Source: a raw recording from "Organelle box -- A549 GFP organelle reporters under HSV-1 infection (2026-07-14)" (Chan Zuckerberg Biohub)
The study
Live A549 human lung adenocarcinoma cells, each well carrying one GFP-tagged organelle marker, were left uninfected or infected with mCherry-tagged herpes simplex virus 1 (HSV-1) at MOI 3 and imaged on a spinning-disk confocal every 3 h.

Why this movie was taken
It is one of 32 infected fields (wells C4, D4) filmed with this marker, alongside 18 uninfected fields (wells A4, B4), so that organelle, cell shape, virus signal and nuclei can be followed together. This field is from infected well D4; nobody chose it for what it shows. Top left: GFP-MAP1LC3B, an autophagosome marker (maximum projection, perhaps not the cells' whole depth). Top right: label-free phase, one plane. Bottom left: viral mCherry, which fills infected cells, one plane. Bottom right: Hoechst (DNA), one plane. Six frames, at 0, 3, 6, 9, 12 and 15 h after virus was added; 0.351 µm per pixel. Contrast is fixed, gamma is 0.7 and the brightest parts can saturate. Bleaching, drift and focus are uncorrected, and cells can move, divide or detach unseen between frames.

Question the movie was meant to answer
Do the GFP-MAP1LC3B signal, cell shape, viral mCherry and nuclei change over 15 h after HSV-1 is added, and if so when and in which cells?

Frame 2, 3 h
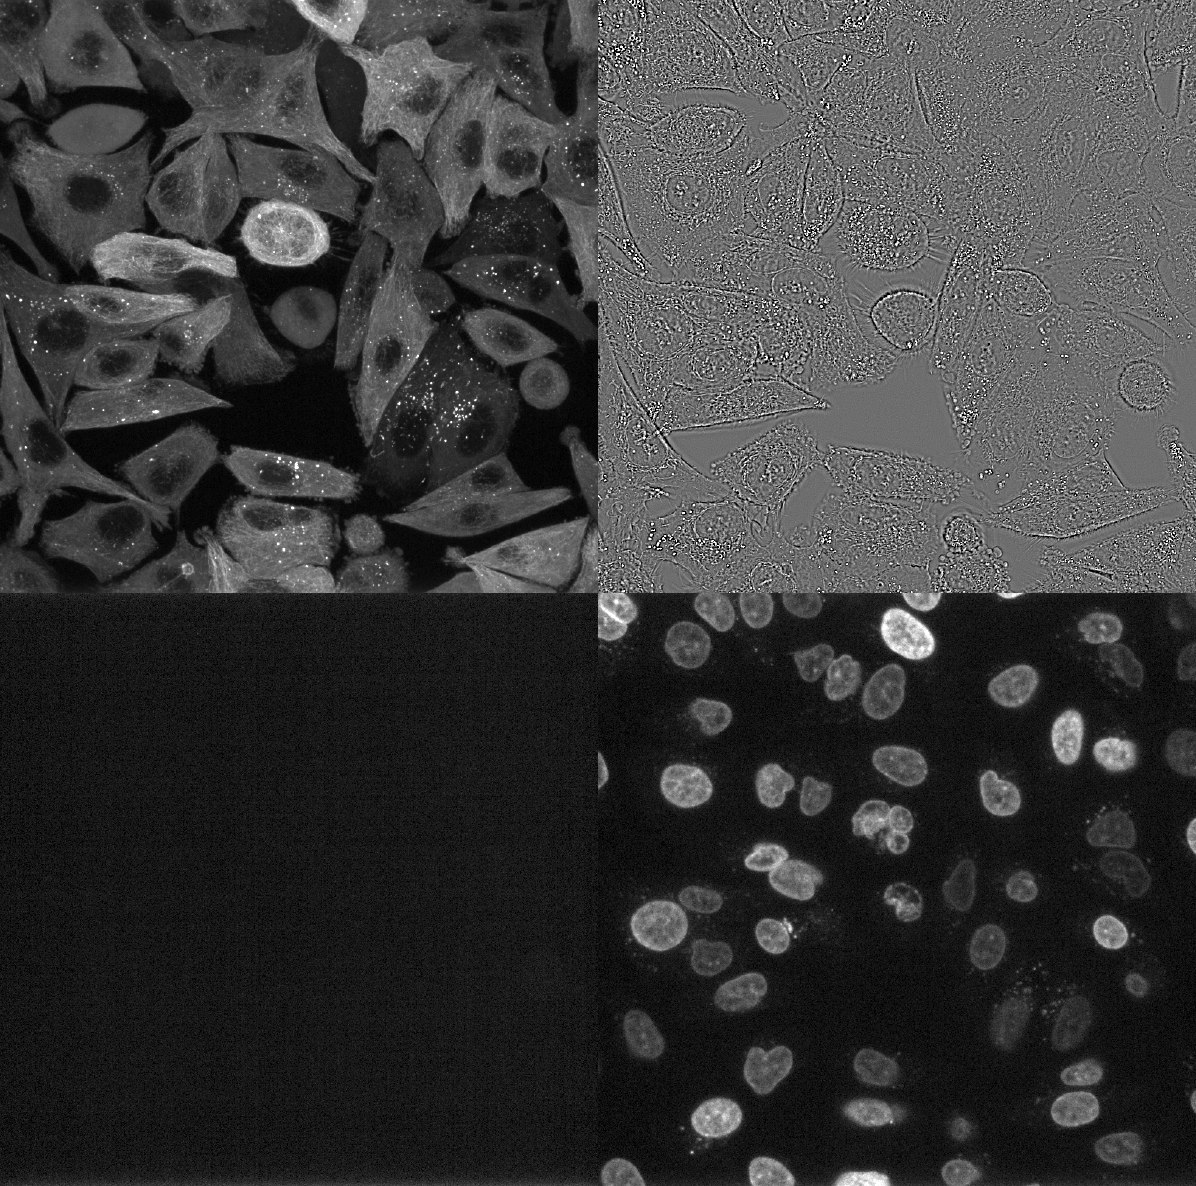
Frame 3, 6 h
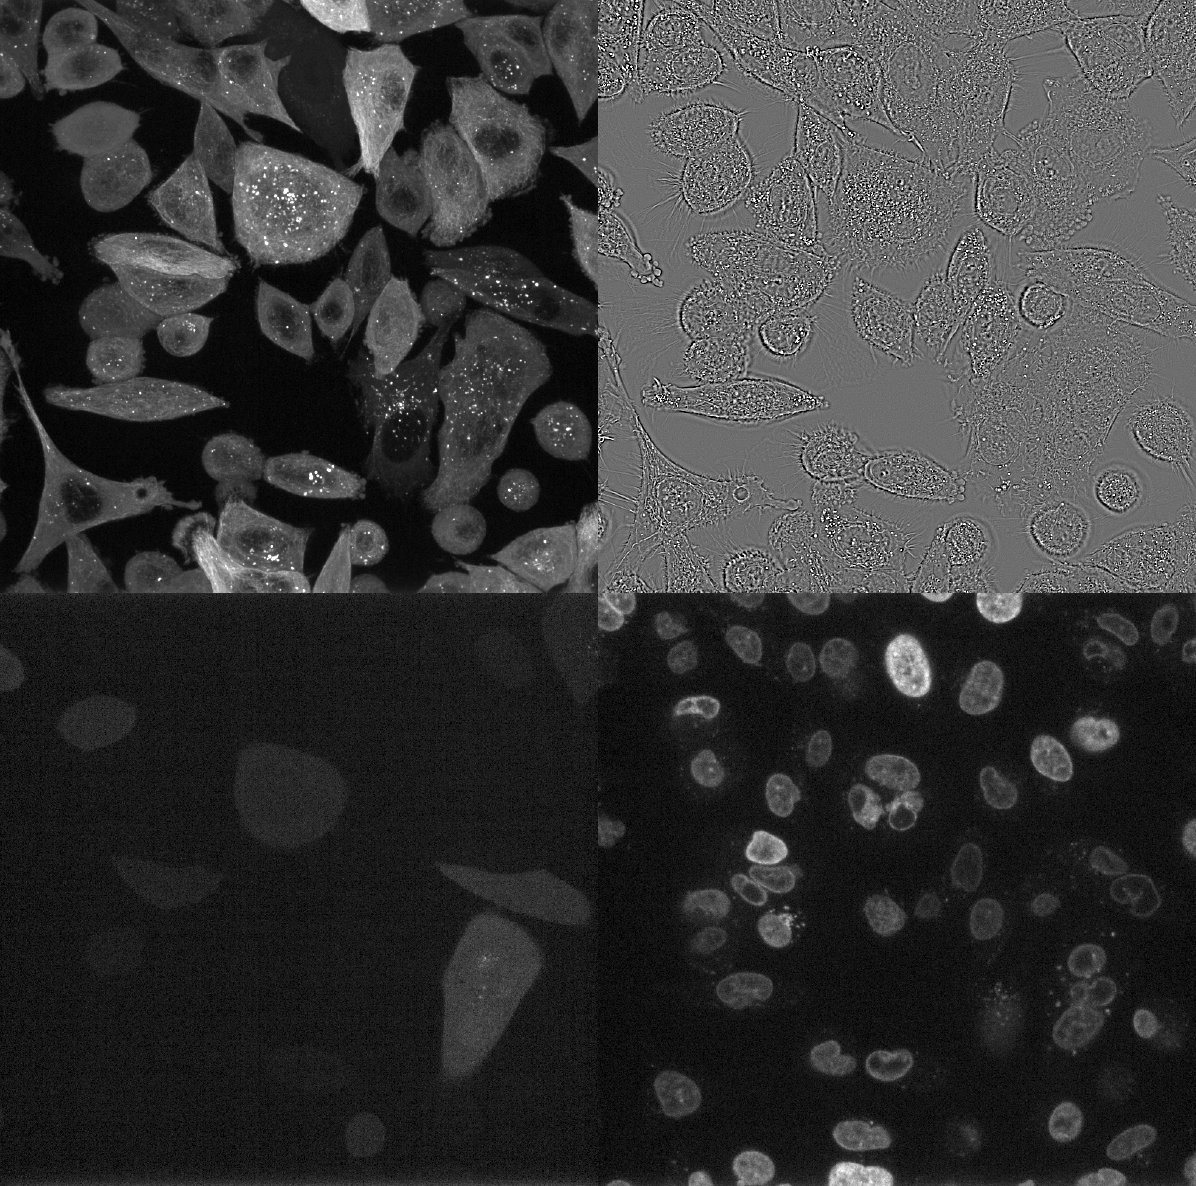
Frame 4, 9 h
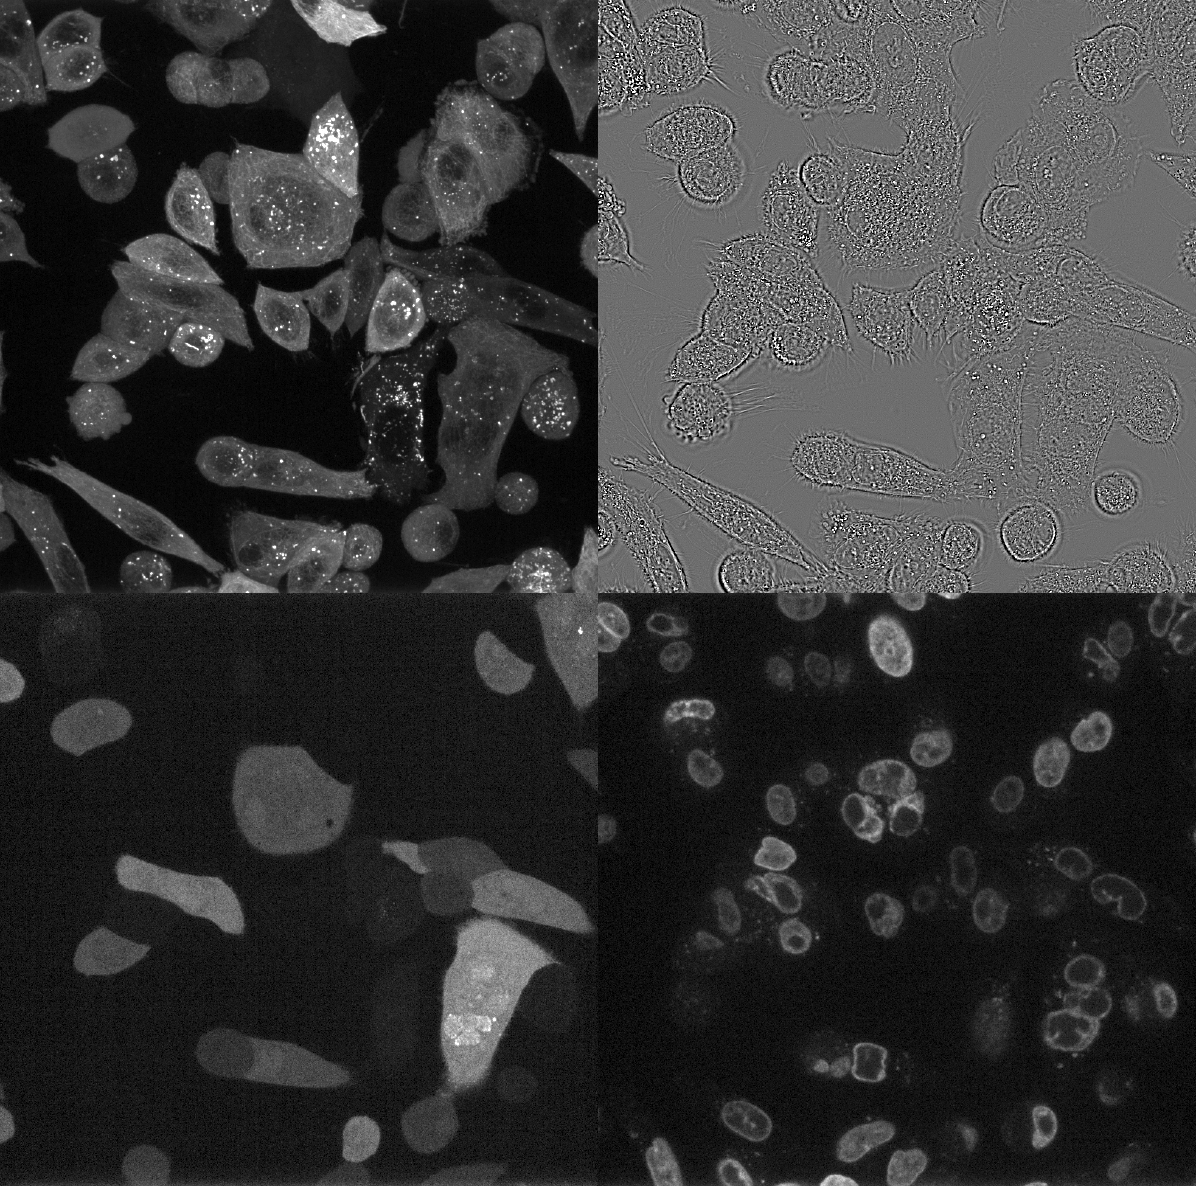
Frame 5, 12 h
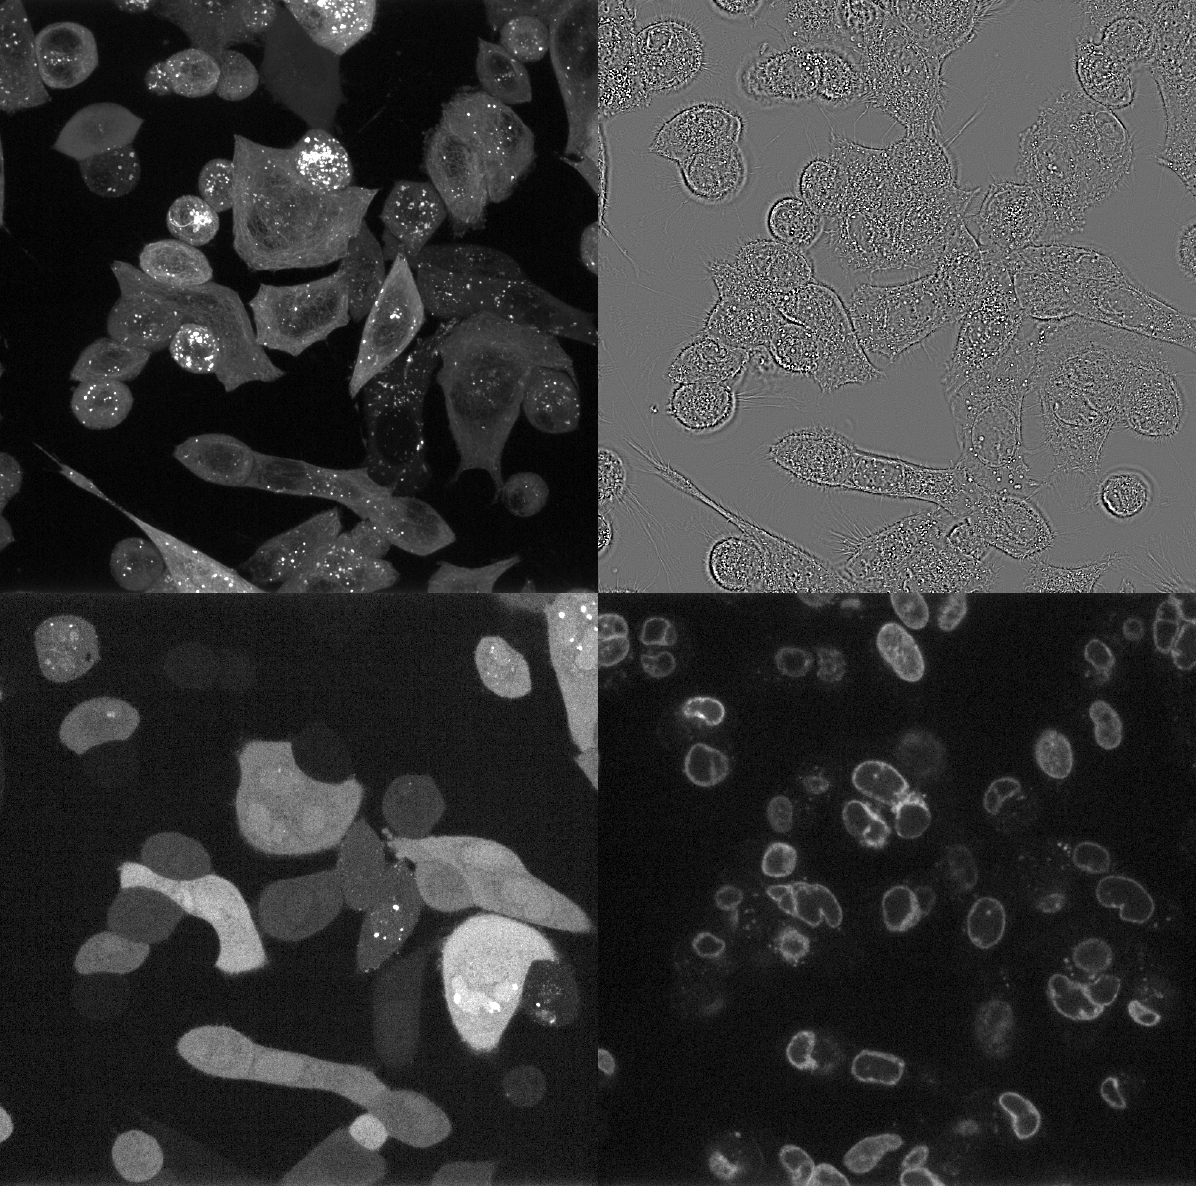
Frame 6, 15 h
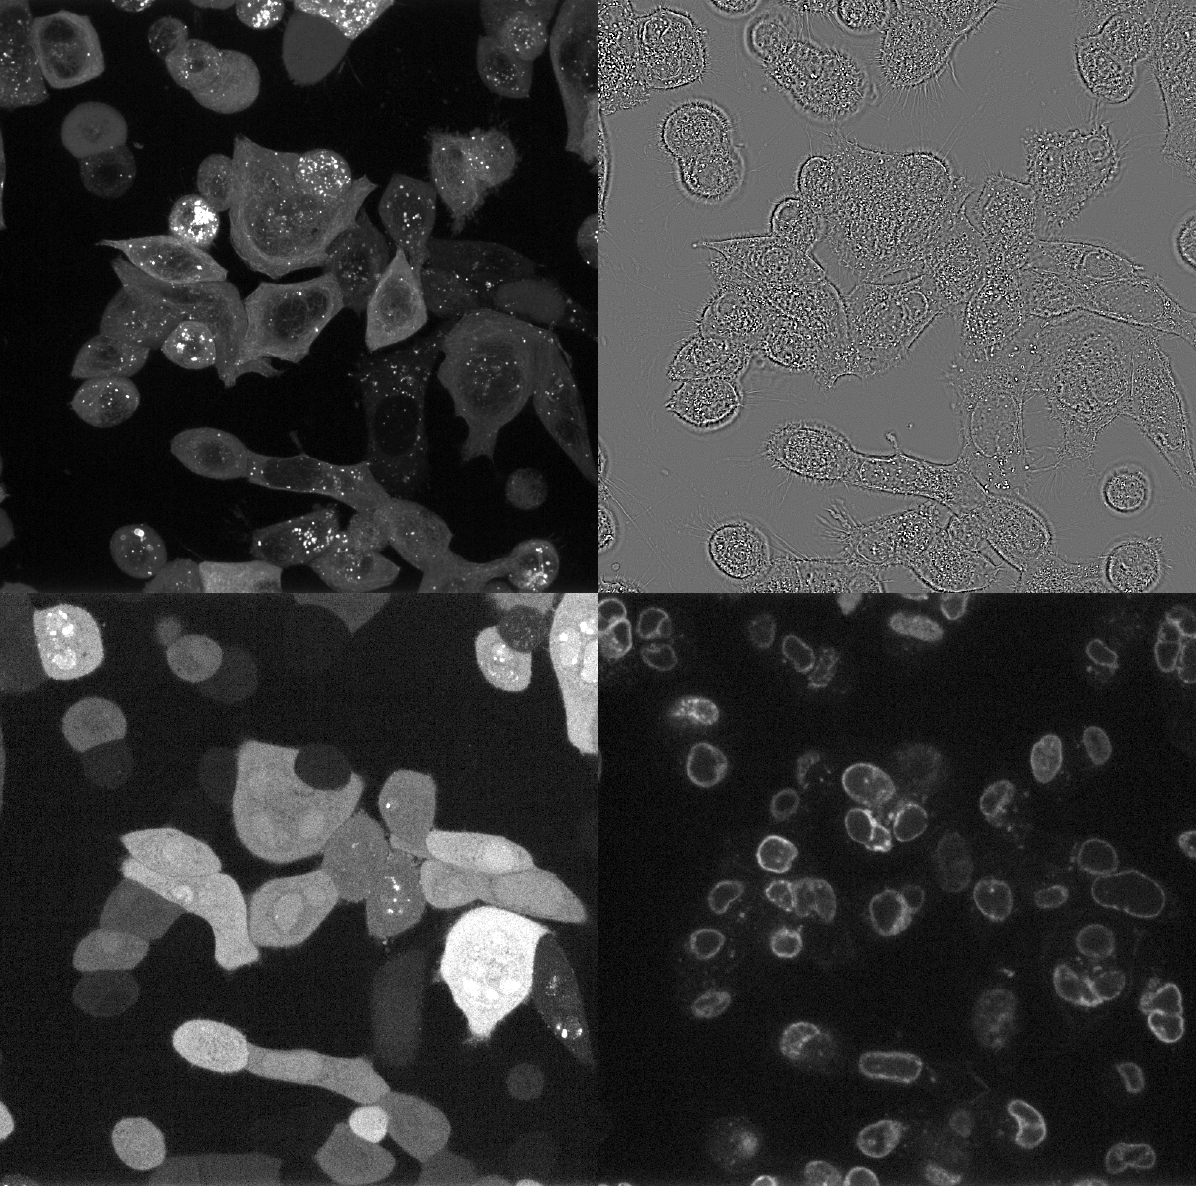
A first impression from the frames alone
LC3B puncta first accumulate in the infected well, then are scarcest in cells with most viral reporter. Seen and measured in the notes: puncta cover rises between 3 and 9 h, while at 12 h puncta occupy less area in the brightest mCherry cells than in dim ones. Within single cells, puncta thin as mCherry rises (upper fused body, a respreading cell), and a puncta-packed cell dims as its weak mCherry doubles. Known: ICP34.5 and Us11 or Us3 restrain autophagy. Inference: a cell-by-cell two-step response, induction then viral suppression. The opposite causality is equally open: high LC3B load may delay viral expression, or stressed rounded cells may concentrate puncta and express poorly. Rounding compresses the projected area and host shutoff dims GFP.

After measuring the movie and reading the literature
Autophagy dots rise, then fall as virus takes over
In herpes-infected lung cells, dots of an autophagy marker thickened in 27 of 30 tracked cell regions before the viral reporter came on and thinned in 41 of 58 during the three hours after, so at 12 hours the cells with most reporter had the fewest dots; why they thin was not tested.

Autophagosome-marker puncta do two opposite things in these HSV-1-infected A549 cells. First they accumulate. The share of GFP-LC3B in puncta climbs from about 3% at 3 h to 8-10% in four of four infected fields, while two of two uninfected fields stay near 2%. Cells also shrink and vanish, so the number of puncta per field falls; density is what rises.

Then cells diverge. At 9 h puncta and viral mCherry are unrelated. At 12 h brighter cells have fewer puncta in four of four fields (pooled rho -0.35, n=178; -0.33 after area, circularity and GFP are removed). The relation fades by 15 h and is not significant at 18 h. The first reader's statement is right for that window, not for frames 3-6.

Tracking gives the order. In 27 of 30 regions puncta thickened from 6 to 3 h before the reporter was detected; in 41 of 58 they thinned in the 3 h after. There was no change in the last 3 h before detection and no further fall after the first 3 h; with a stricter onset threshold puncta even rebounded (21 of 32). The early rise can be followed only in late-onset cells, so clock time and onset are mixed there.

Does LC3B hold back the virus instead? From 9 to 12 h, mCherry predicts fewer later puncta (partial r -0.49, n=119) and puncta do not predict later mCherry (0.02). Restricting to stable, unsaturated tracks shrinks this to -0.32 with a reverse of +0.18 (n=70), and at 6-9 h the restricted direction is unclear. Delay by LC3B is therefore unlikely in general, but a minority of packed, persistently dim cells cannot be excluded. Many reporter-negative nuclei have partly cleared centres at 12 h, so those cells are plausibly late rather than uninfected, though the index depends on focus.

Could the imaging make this? GFP is a projection and mCherry one plane. Rounding stacks puncta in projection, and out-of-plane cells can look dim; the relation persists among round compact regions (-0.55, n=41), so projection contributes but is not enough. Direction counts alone are weak: 23 of 33 uninfected regions also rose slightly from 9 to 12 h, and background mCherry gave chance correlations up to +0.59 in one uninfected frame.

The mechanism is untested. GFP falls in 56 of 58 tracks after onset, so pool loss contributes, and completed flux would also erase GFP puncta, as bulk blots in another line were read (PMC11311385). Viral suppression is established elsewhere and only inferred here.

Early induction then restraint is the review-level view (PMC9655901). What is left as new is its order around reporter onset in single live cells, in four fields from two wells. A tandem reporter with bafilomycin would decide the cause.

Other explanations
1. High LC3B load delays viral expression: about 10%. Reverse lag 0.03 at 6-9 h, 0.02 at 9-12 h, and positive (0.21) at 12-15 h; only strict 6-9 h tracks lean its way (-0.14, n=40). A minority of packed, persistently dim cells could still be restricted. 
2. Host shutoff or turnover drains GFP-LC3 so puncta drop below detection: about 35% as main cause of the fall. GFP falls in 56/58 tracks from onset to +3 h; absolute-threshold area drops more (5.7 to 3.1%) than relative (7.0 to 5.7%). Against it as the whole story: local-GFP-normalised metrics also fall. 
3. Completed flux, with GFP quenched and LC3 consumed in lysosomes: about 25%; not separable with GFP alone. 
4. Rounding concentrates puncta in projection: contributes, not sufficient. Relation survives shape correction and is -0.55 in round compact regions (n=41), -0.26 in non-round (n=101). 
5. Some reporter-negative cells are bystanders, abortive or dying: open. At 15 h their nuclei are less cleared (1.01, n=15). 
6. Focus: mCherry is one plane, GFP a projection; some out-of-plane cells may be called dim. Many dim cells show as dark discs in the mCherry plane, so lie in it. 
7. Segmentation and tracking errors: real; removing unstable tracks weakened the lag.

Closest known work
Nearest: PMC9655901 (opened), review. Same: autophagy usually stimulated early in HSV-1 infection, then countered by ICP34.5, Us11, Us3, strongly cell-type dependent. Differs: the passages I read gave no live single-cell time course. Left as new: the order of rise and fall around reporter onset in single A549 cells, and no sign that puncta load forecasts reporter delay. 
PMC6401484 (opened in part): GFP-LC3 clusters in infected mouse ganglia lie almost entirely in antigen-negative neurons, occasionally in positive ones. Same: LC3 structures and viral antigen largely exclude each other. Differs: fixed tissue, neurons, attributed to interferon and delayed closure, no tracking. 
PMC11311385 (opened): blots of infected H4 cells; LC3-II down from 4 hpi, LC3-I from 8 hpi, read as enhanced degradation, not suppression. Same: LC3 loss. Differs: bulk, no early rise in the passage read; supports rival 3. 
PMC12294389 (opened): GFP-LC3B puncta in cytoplasm of HSV-1-infected cells, none in nucleus; warns puncta can be aggregates or blocked flux. Differs: no relation to reporter level. 
PMC3416809 (opened in part): GFP-LC3 in HSV-1-infected L and gro29 cells; virion colocalisation in gro29 only. Different question. 
PMC10374626 (opened by word search): single-cell HSV-1 state landscape; no match for autophagy or LC3. 
PMC6570482, PMC7948757 (openings only): live heterogeneity and staged HSV-1 reporter; no LC3 relation in what I read.

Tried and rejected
Shape and diffuse GFP as full explanations. Nine puncta definitions all keep the 9-12 h forward lag (-0.27 to -0.60), reverse near 0. Pre-existing puncta predicting late onset: regions dim at 12 h had no more puncta at 6 or 9 h than those bright (3.3 vs 5.1; 4.7 vs 6.4). Puncta load tracking nuclear clearing among dim cells: none (rho -0.07, n=29). 
Saturation: the packed dim cells saturate (up to 23% of one region), which understates their puncta intensity; dropping saturated and size-changing tracks together weakened but kept the sign. 
Null for the correlation: in uninfected fields mCherry is camera background, and rho with puncta ran from -0.24 to +0.59 per field and frame. The +0.59 (A4_1, 15 h) is unexplained and warns that single-field rho values of 0.2-0.3 are weak evidence; all four B4_7 values were negative. 
Not done: bafilomycin, tandem reporter, mutants, the other 28 infected fields, hand-corrected segmentation. A check failed on syntax; rerun as a check.

